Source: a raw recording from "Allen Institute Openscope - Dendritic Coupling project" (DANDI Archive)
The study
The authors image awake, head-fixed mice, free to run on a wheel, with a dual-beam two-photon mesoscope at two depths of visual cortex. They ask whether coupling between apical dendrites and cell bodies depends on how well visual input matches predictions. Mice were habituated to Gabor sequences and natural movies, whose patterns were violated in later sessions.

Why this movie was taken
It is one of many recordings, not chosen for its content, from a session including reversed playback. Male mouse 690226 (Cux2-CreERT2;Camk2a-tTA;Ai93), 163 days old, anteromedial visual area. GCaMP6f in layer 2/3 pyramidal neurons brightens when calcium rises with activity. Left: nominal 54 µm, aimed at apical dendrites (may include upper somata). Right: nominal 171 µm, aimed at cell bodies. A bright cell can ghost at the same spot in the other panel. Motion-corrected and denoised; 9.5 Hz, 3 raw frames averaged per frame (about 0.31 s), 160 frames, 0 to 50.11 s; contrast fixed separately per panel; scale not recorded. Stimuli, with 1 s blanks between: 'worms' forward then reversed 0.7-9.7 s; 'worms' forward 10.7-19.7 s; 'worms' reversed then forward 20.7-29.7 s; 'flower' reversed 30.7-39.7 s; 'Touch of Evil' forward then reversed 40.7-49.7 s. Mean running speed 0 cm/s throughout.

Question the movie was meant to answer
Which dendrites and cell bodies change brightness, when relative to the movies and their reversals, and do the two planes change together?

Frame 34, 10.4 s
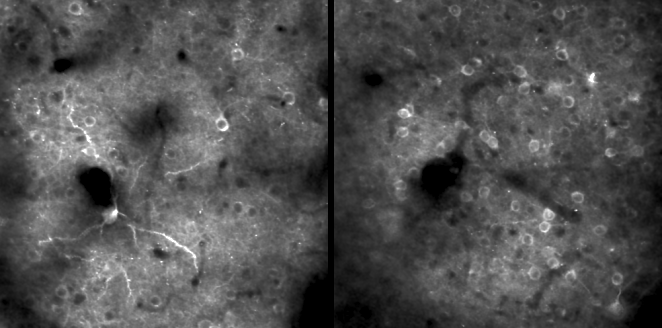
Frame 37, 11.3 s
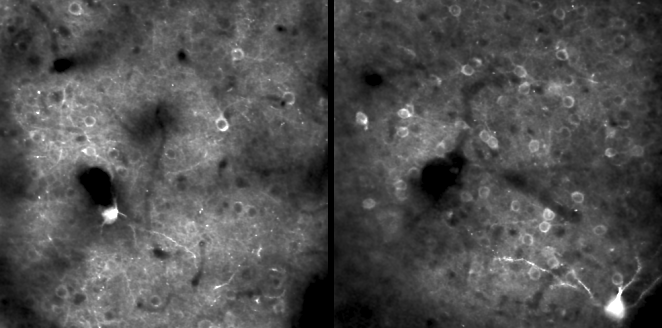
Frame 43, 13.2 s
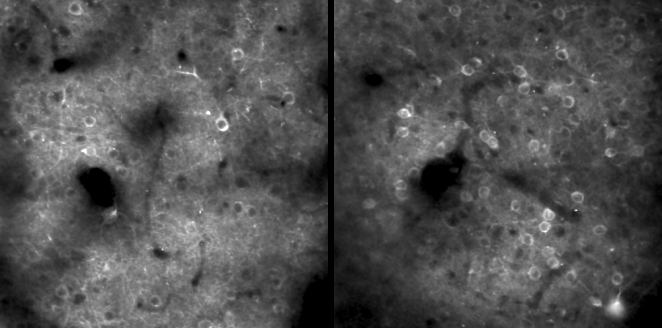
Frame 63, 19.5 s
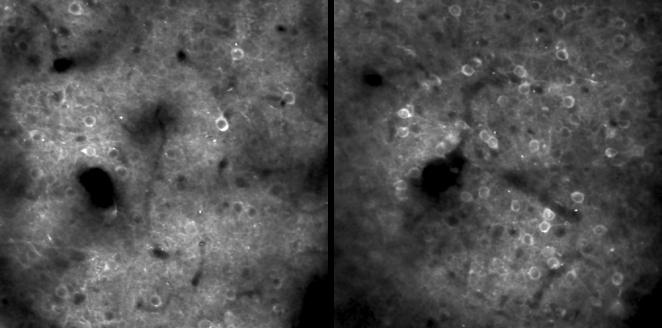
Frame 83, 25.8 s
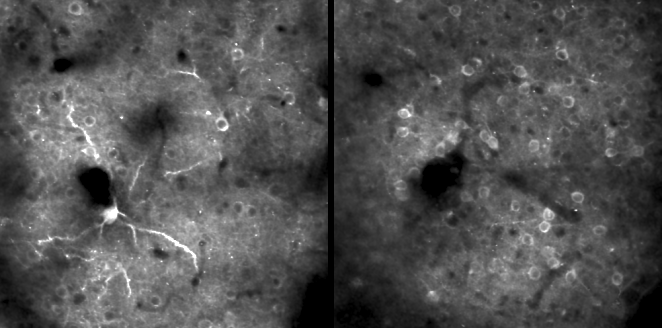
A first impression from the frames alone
Every large layer 2 burst is followed about 1 s later by a flare of the same deep edge neuron. Seen in frames and notes: the layer 2 neuron's three large bursts begin near 10.1-10.4, 25.5 and 40.3 s. The deep edge neuron flares near 11.0-11.3, 26.8 and 41.9 s, so all three bursts are followed, at lags of roughly 0.6 to 1.6 s. In the last two cases a deep soma brightens in between (26.5 s, and about 40.7-41.3 s). In the 26.8 and 41.3 s sheets the bright soma appears to sit at the same place, so part of a three-cell order may repeat. The notes treat these as separate events. Inference: this could be a recurring sequence across depths, or two cells reading different phases of one slow network event. The lag is far too long for one synapse. The edge neuron also flares without a layer 2 burst (0, 4.7 and 8.2-8.5 s), and the pattern was picked after viewing, so chance is a real alternative.

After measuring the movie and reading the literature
Three-for-three cell order that chance could give
In one 50-second clip, 3 of 3 large bursts (but only 3 of 7 of all bursts) in an upper cortical neuron were followed about a second later by a flare in one deeper neuron, and so few events cannot tell a real link from coincidence or shared visual timing.

The test that would settle this, lagged correlation over the full session with stimulus-locked activity removed, cannot be run on a 50 s clip. What follows separates what is seen from what is guessed.

Seen: an upper-plane pyramidal neuron beside a large vessel makes three large bursts, starting at 10.4, 25.5 and 40.3 s. A deeper neuron at the tissue edge flares at 11.0, 26.8 and 41.6 s. So 3 of 3 large bursts are followed, at 0.63, 1.26 and 1.26 s. Both light their own dendrites at different positions and times, so crosstalk does not explain the order. The same soma brightens in between in 2 of 3 sequences. Averaging makes lags coarse by about 0.3 s but leaves the order.

Limits: only 3 of 7 layer 2 events of any size are followed (p=0.12), and 3 of 5 edge onsets are preceded. The middle cell is silent in sequence 1 and fires twice without the edge neuron. In two other movies of this mouse the edge neuron flares 11 times without a visible layer 2 burst, but the layer 2 cell does not burst there, so the sequence is untested.

How surprising is it? The answer depends on how much selection is allowed for. The named pair alone gives p=0.031. Allowing any unit to follow this layer 2 cell gives 0.07; allowing any pair gives 0.32, or 0.07 with a stricter event threshold, while looser thresholds leave no perfect pair. The three-cell order gives 0.012, uncorrected for choosing the middle cell. I lean to coincidence, about 60%, without having shown it.

Shared visual timing is the next candidate. Large layer 2 bursts begin within 1 s of a movie ending or reversing (3 of 3), and edge flares, over two movies, within 2 s of a start or reversal (8 of 13, null 4.1, p=0.012). Since a start follows an end by 1 s, separate responses could produce the order. The windows were chosen after looking, a 1 s window gives 4 of 13 (p=0.13), the third movie gives 0 of 3, and shifting by whole trials does not reproduce the order.

A true recurring sequence stays possible, about 13%, its mechanism untested. Sequences on a scale of about 1 s in layer 2/3 of mouse visual cortex are already reported (PMC8376248); only this pair would be new. No paper for the dataset was found. The excerpt is 1.3% of the session and could itself create the coincidence. Interest is low unless the full session shows an excess.

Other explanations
1. Shared stimulus timing, about 25%. For: large layer 2 bursts begin within 1 s after a movie end or reversal in 3 of 3 (p=0.045), all events 5 of 7 (p=0.02); edge onsets in main plus rec_15985583 fall within 2 s after a start or reversal in 8 of 13 (null 4.1, p=0.012). Against: windows chosen after looking; with a 1 s window only 4 of 13 (p=0.13); main alone 3 of 5 (p=0.19); 0 of 3 in rec_15985511; most transitions evoke nothing. Shifting edge events by whole 10 s trials keeps 0 or 1 of 3 followed, against a fixed response on every trial, though 4 shifts are too few for a test.
2. Real recurring sequence, or two phases of one slow network event, about 13%. For: the numbers listed as against chance. Against: 4 of 7 layer 2 events unfollowed, 2 of 5 edge onsets unpreceded, middle cell missing once and alone twice. Population onsets rise only to 5-6 per 3 frames against a mean of 3.1, including these cells. Mechanism untested.
3. Crosstalk, motion, splicing or denoising, about 2%.

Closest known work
Nearest: PMC8376248 (passages read). Two-photon multiplane imaging of layer 2/3 mouse visual cortex; seqNMF finds neuronal sequences in windows of about 1 s, persisting across days in spontaneous and evoked activity (Fig 4 suppl 3 caption); circular-shift surrogates for coactivity. Same: layer, cortex, time scale. Differs: population sequences over longer recordings. Left as new: only this particular pair, or triplet, across two depths in AM, and that is not shown to exceed chance.
PMC8397750 (passages read): V1 neurons answer natural movies in sparse, precisely timed episodes, which could give fixed orders between cells; V1 and identical repeats, not AM.
PMC10860604 (passages read): pattern violations in somata and distal dendrites; passages contain no pairwise lag.
PMC3689151 (abstract in search only): repeating sequences in hippocampal CA3 ex vivo at millisecond precision.

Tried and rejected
- My earlier draft cited a perfect pair in rec_15985511 as an equal example from unrelated cells. On viewing, the follower is a small bright punctum, not a soma, whose owner is unknown; withdrawn as evidence.
- Random placement of edge events gives p=0.003; goes against chance, but ignores event clustering and pair choice.
- 16 ROIs follow all three bursts; by position and onset they look like parts of the two neurons, and derivative clustering leaves only the edge neuron.
- The layer 2 dendrite mask moved to other movies gave weak mixed fluctuations; not used.
- A follower count that included the layer 2 cell (P=0.10) was redone with it fixed (P=0.07).

